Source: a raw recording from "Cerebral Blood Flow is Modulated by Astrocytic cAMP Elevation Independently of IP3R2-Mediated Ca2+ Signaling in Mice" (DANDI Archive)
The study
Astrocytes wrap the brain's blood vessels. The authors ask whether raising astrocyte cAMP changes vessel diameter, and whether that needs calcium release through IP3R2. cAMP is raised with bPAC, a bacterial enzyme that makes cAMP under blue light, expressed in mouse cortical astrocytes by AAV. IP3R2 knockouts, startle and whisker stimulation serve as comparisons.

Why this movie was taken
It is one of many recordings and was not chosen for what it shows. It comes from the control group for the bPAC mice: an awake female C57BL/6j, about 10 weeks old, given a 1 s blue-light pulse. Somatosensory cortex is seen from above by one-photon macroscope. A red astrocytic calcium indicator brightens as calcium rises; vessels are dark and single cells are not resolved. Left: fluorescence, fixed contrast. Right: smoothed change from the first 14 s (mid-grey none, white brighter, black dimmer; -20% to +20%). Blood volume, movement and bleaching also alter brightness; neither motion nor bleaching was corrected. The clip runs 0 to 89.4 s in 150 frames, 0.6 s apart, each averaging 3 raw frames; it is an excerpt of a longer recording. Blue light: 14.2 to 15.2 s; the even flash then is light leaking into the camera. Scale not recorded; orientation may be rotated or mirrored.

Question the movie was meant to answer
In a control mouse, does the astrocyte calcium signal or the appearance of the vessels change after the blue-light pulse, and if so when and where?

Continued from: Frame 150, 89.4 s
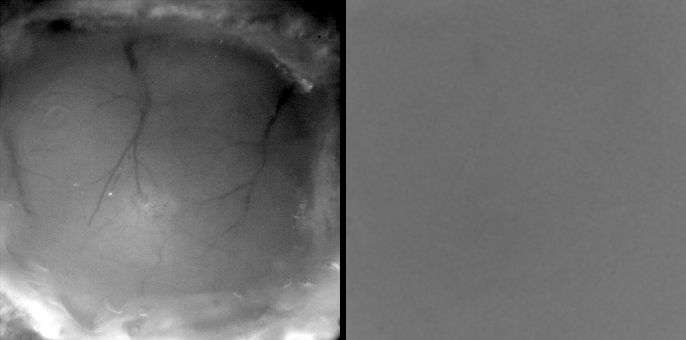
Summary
Cortical astrocytes raise calcium together when a shared signal such as noradrenaline reaches them; in other work, noradrenaline rises just before astrocyte calcium and tracks arousal even in still mice (PMC10089924), receptor-driven IP3 opens IP3R2, and pumps then clear the calcium. Here their pooled indicator signal stays near rest until the blue pulse, when leaked light hides it (14.4 to 15.0 s). An excess of about 2 to 2.5% remains from 15.6 to 16.8 s and is nearly gone by 19 s; its cause is open.

A widespread rise begins near 25 s, crests between 31.2 and 33.6 s at roughly 11 to 12% beside the central vessel and 7 to 8% elsewhere, and is nearly over by 36.6 s. The signal then wavers up to 2.5% below baseline. A second rise starts around 69 s, peaks at 73 to 74 s at roughly 10% beside that vessel and 6 to 8% across it, ends by 78 s and is followed by another undershoot. Both rises are nearly synchronous, which fits arousal, but behaviour is not visible, and blood absorption or movement may shape the signal. No surface vessel shows a large or lasting change in width.

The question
The movie answers this partly. No sustained astrocyte calcium rise follows promptly: the cortex is near baseline from 19.2 to 24.6 s. The brief excess before that could be photoswitching, a small response to seeing the flash, or a change in blood absorption. It lasts longer than the half-second decay of a related mApple-based sensor (PMC11095934), so photoswitching alone fits poorly. Widespread rises do occur later (25.2 to 36.6 s and 69.0 to 78.0 s), strongest beside the central vessel. The second had no pulse just before it. In another awake recording of this mouse a similar rise was already under way before the pulse, and under anaesthesia (with a shorter pulse) none appeared, so both are probably spontaneous, though one trial cannot exclude a delayed effect on the first.

The vessels show no clear response to the light. The central trunk lightens, with a narrowing of at most a tenth, early in both later events; its main branch darkens as each event falls (about 34.8 to 37 s and 76 to 79 s). Trunk and branch also darken at 49.8 to 58 s, and the trunk again at 89.4 s. Small diameter changes would go unseen.

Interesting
1. The cortex beside the central vessel brightens most in both events, by about one and a half times the rest, although regions rise and peak within a second or two of each other. Astrocytes there may receive more noradrenaline or release more calcium, or simply carry more indicator. The repeat is sure, the cause is not. Imaging a noradrenaline sensor and mapping expression over many events would help.

2. Each event falls within about 3 s, quickly for astrocytes, while the main branch darkens, and then undershoots most where it had risen most. Added blood absorption may cut the signal short, or pumps may draw calcium below rest. Bleaching probably supplies part of the undershoot: the anaesthetised recording of this mouse sinks steadily by about 2.5% in 90 s. Blood remains a guess. Recording haemoglobin reflectance, or a calcium-insensitive fluorophore, alongside calcium would separate them.

3. The central trunk brightens at 27.6 and 31.2 s and again from 70.8 to 73.8 s, then fades while tissue signal is still high. Brief constriction followed by slight dilation or filling is possible, and its repetition strengthens it, but confidence is modest because the cortical margin brightens too, suggesting movement or a change of focus. Motion-corrected two-photon diameter measurements with pupil and locomotion tracking could test it.

